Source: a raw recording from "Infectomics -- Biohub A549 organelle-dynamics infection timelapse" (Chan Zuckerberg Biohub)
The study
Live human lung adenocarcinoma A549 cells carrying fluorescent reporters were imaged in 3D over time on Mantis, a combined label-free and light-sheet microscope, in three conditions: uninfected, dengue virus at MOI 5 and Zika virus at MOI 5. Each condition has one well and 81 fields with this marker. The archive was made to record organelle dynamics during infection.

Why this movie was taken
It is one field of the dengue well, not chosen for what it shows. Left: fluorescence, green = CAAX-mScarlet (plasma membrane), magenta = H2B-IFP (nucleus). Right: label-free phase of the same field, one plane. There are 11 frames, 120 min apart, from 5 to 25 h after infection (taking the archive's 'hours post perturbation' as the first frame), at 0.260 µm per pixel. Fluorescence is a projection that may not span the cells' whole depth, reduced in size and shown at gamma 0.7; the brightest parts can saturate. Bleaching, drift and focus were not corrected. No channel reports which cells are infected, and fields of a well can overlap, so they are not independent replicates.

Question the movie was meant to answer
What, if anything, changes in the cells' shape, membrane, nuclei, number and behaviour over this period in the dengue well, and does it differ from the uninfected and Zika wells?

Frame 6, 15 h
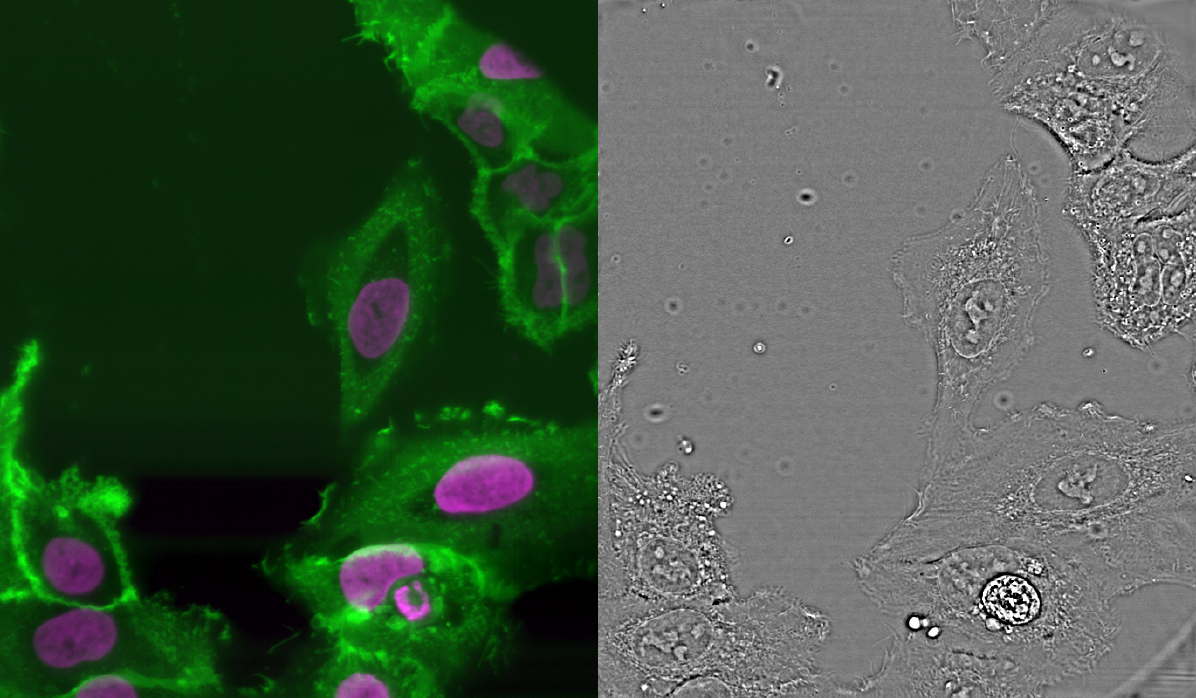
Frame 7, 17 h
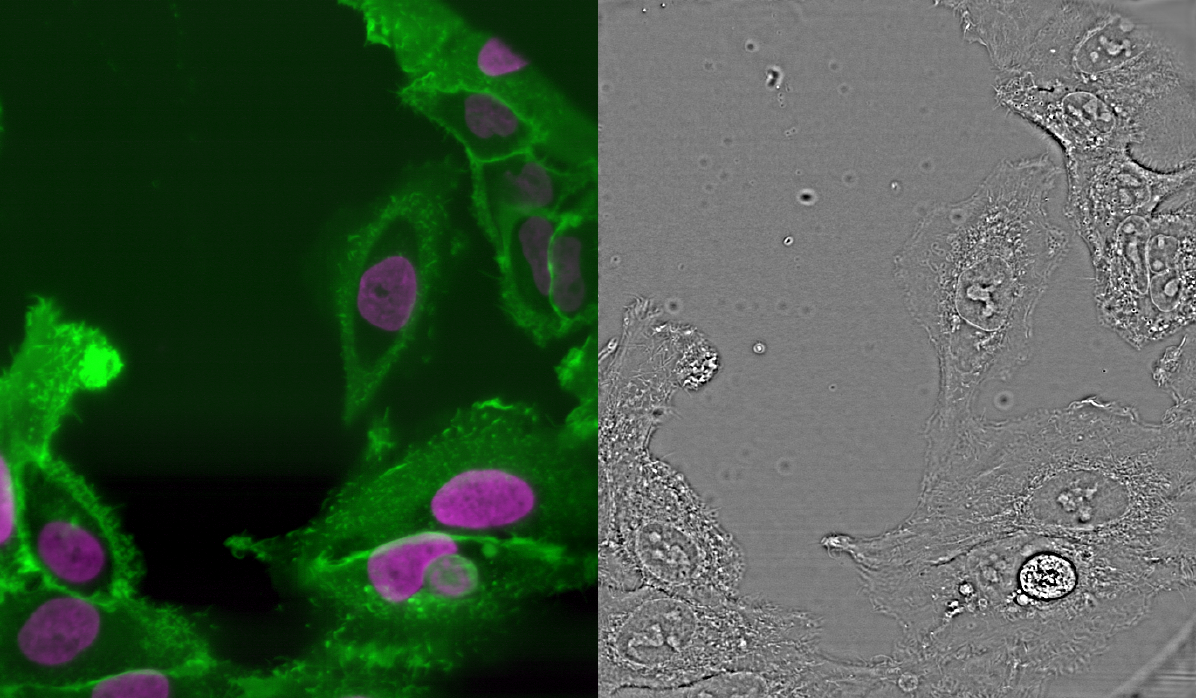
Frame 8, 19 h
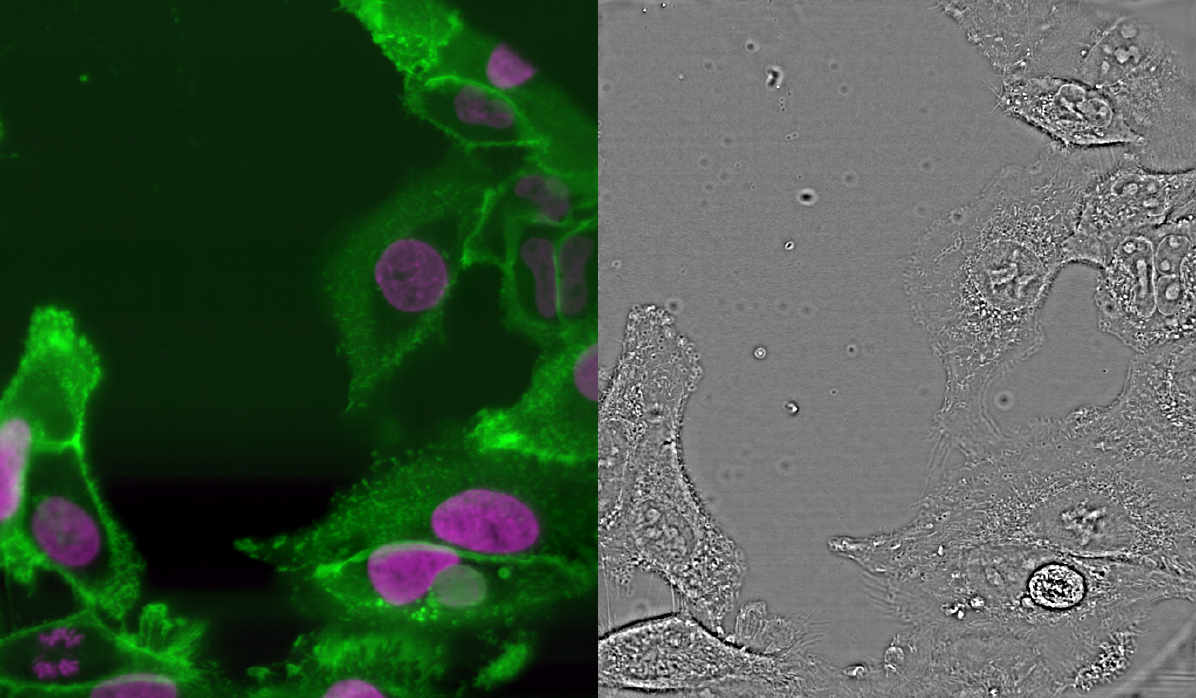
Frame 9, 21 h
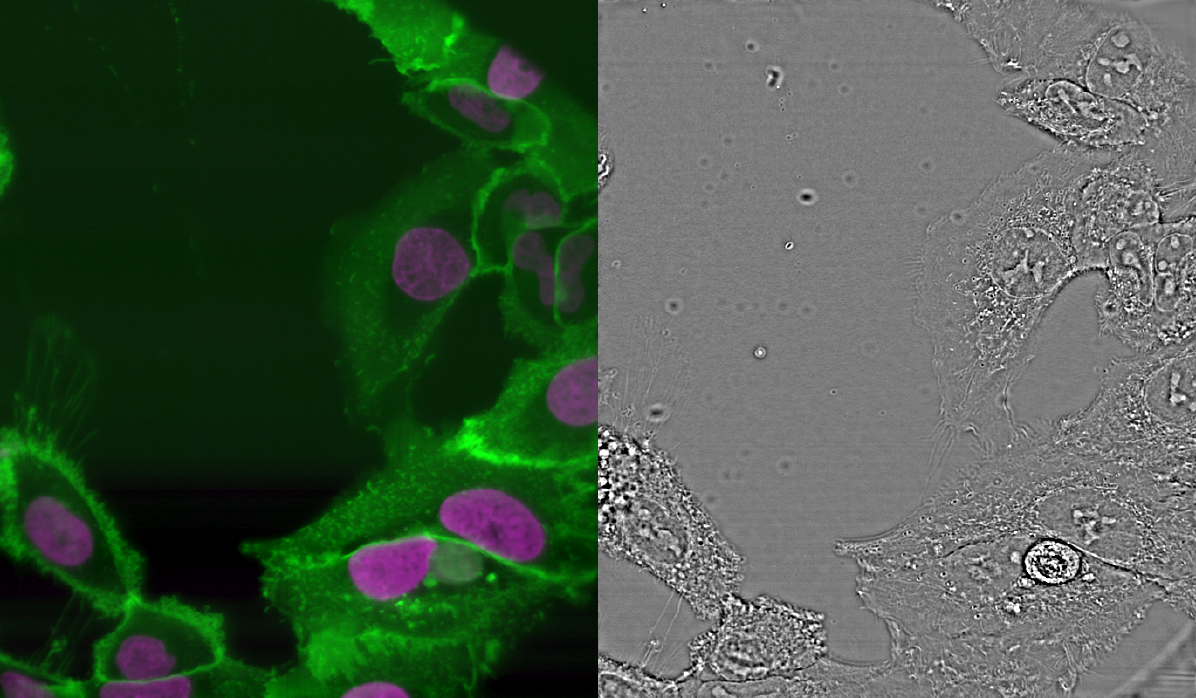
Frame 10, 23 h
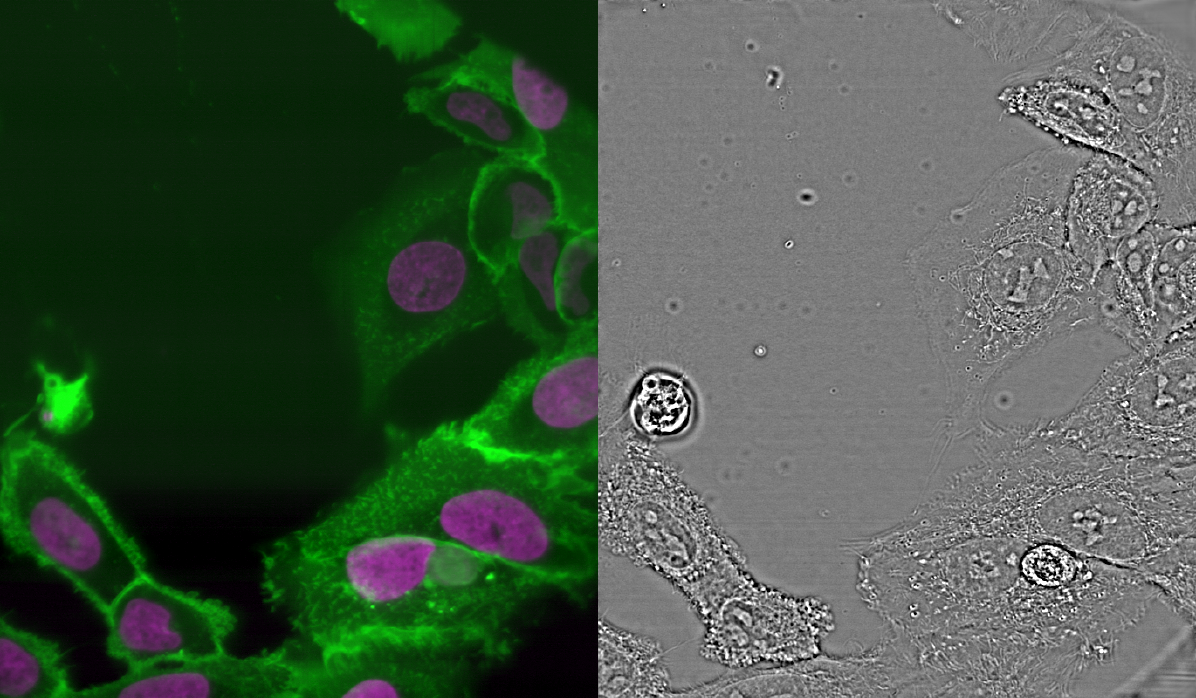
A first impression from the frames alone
The engulfed cell loses membrane compartmentation and nuclear form within about 2-4 h, but its residue lasts to the end. Seen: the CAAX ring is thick at 13 h and patchy at 15 h, when CAAX signal inside the body rises. H2B is a small ring at 15 h and a diffuse disc by 17 h. A refractile granular sphere and a pale signal remain at 25 h, and the sphere shrinks only slowly. Known: entotic vacuoles acidify as the inner cell dies, and red fluorescent proteins resist lysosomal proteases. Inference: membrane and nuclear barriers fail early, and slow clearance of protein follows. This order (permeabilise first, clear for 8 h or more afterwards) is a testable rule for how an epithelial host handles a whole cell. Autofluorescence could account for part of the residue.

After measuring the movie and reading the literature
A swallowed cell dissolves, but its remnant persists
In the one such event found, a cell swallowed by its neighbour loses first its bright outline and then its nucleus within about four to six hours, and a glowing ball, only slightly smaller, remains ten hours after the outline went.

This is one event, in one of six movies opened. The tests that would settle mechanism (pH, membrane integrity, z-stack, unlabelled inner cell, infection marker) cannot be run here.

One cell carries another pressed into its crescent-shaped nucleus. Until 11 h the inner cell looks intact: a CAAX ring encloses a dark interior and a nucleus with a nucleolar hole. At 13 h it has shrunk. By 15 h the ring is gone: closed at all angles from 7 to 13 h, with contrast 0.68-0.82, it falls to 0.02-0.06 in 6 of 6 later frames, even with centre and radius left free. H2B is then still a bright condensed ring; it is a pale disc at 17 h and uniform from 19 h. So membrane contrast goes within one interval, and nuclear form over the next 2-4 h.

The residue is real. From 17 h both labels fill the sphere seen in phase, CAAX exceeds its surround in 5 of 5 frames, and H2B at 25 h is about nine times host cytoplasm. The sphere's area falls 24% in 10 h.

Some measurements go against a simple reading. At 15 h, interior CAAX is below its surround, so leakage of label into the body at that time is not shown. From 19 to 25 h the disc's H2B falls 39-47%, more than 6 of 6 live nuclei, but those fall 8-32%, and the inner nucleus varied twofold in projection while still intact. Faster H2B loss is therefore likely, not established. CAAX barely changes, so 'slow clearance of protein' is not seen in that channel.

Projection could produce the intensity trends and part of the 15 h signal. It is unlikely to produce lasting ring loss or H2B dispersal. Gamma was undone; saturation at 13 h makes ring loss an underestimate.

Death followed by vacuolar digestion fits best. Acidification, permeabilisation and cause of death are inferred; the ring also includes host vacuole membrane. Retained mScarlet would explain the plateau, since such proteins resist lysosomal proteases, but autofluorescence may contribute: the only comparison, a dim dying Zika cell, is imperfect.

The order is already in print. In worm embryos a corpse's membrane breaks in the phagolysosome, membrane and histone reporters disperse, and cargo clears later. In MCF7 cells entosis ends in a stage longer than 24 h, with remnants. What is left is the timing in one A549 event. Nothing links it to dengue.

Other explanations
1. Disc is out-of-focus host signal. Against: sharp disc coincident with the phase sphere, CAAX net +0.08 to +0.15 in 5 of 5 frames from 17 h, H2B about 9 times cytoplasm at 25 h, moves with the body. For, at 15 h only: CAAX net is negative. About 0.04 for 17-25 h.
2. Autofluorescence gives most of the residue. For: both channels pale, CAAX flat. Against: H2B-channel signal falls; a weakly labelled dying Zika cell reads 0.05-0.10 (CAAX) and 0.01-0.03 (H2B) at 19-23 h. That comparison may not be equally degraded, and its last frame (0.23/0.08) goes against it, though bright neighbours confound it. About 0.25.
3. Ring loss is a focus or section change. For: phase sharpens at 13-15 h, and the body shifts. Against: contrast stays near zero in 6 of 6 later frames with free centre and radius, while host edges stay visible. About 0.08.
4. H2B decline is bleaching plus projection. Live nuclei fall 8-32%, and the intact inner nucleus varied twofold, so this is not excluded for the 19-25 h decline (about 0.4). It does not explain dispersal.
5. Apoptosis or infection killed the inner cell before digestion. Condensed chromatin at 15 h fits; no reporter tests it. About 0.35, compatible with the main explanation.

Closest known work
Nearest: PMC11581207 (opened, passages). Engulfed C. elegans polar body with membrane and H2B reporters: plasma membrane breaks inside the phagolysosome, both reporters disperse in the lumen, histones disperse about 1 min after membrane breakdown, cargo disappears about 86 min after internalisation. Same order and readout; differs in organism, size and speed.
PMC5624876 (opened, passages): five entosis stages in MCF7 and A431; shrinkage, chromatin condensation, lost nucleoli; stages of about 1, 7, 3, 3 and >24 h with late remnants. Same slow residue in an epithelial host; no H2B or CAAX reporters.
PMC7822940 (opened, passages): keima in MCF10A; internalisation, acidification, death, degradation. pH not measured here.
PMC10085801 (opened, passages): mScarlet-type proteins resist lysosomal proteases; cleaved tags accumulate.
PMC3931630 (abstract only): mCherry released from a lysosomal fusion.
Left as new: at most, the hours-scale timing of both reporters in one A549 cell-in-cell event.

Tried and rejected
My first bleaching comparison used one isolated nucleus (-16%) and the host nucleus (-12%); measuring six nuclei gave -8 to -32%, so 'clearly faster than bleaching' was withdrawn. Phase-contrast search of five other movies found no second full sequence. A round Zika cell inside a ring at 13 h is followed by a spreading cell with an intact nucleus, so not a corpse. A refractile body over an uninfected nucleus had no matching fluorescence and may lie outside the projected depth, so not an autofluorescence control. Automatic phase outlining failed before 15 h. The search for dengue or Zika with cell-in-cell found nothing relevant.

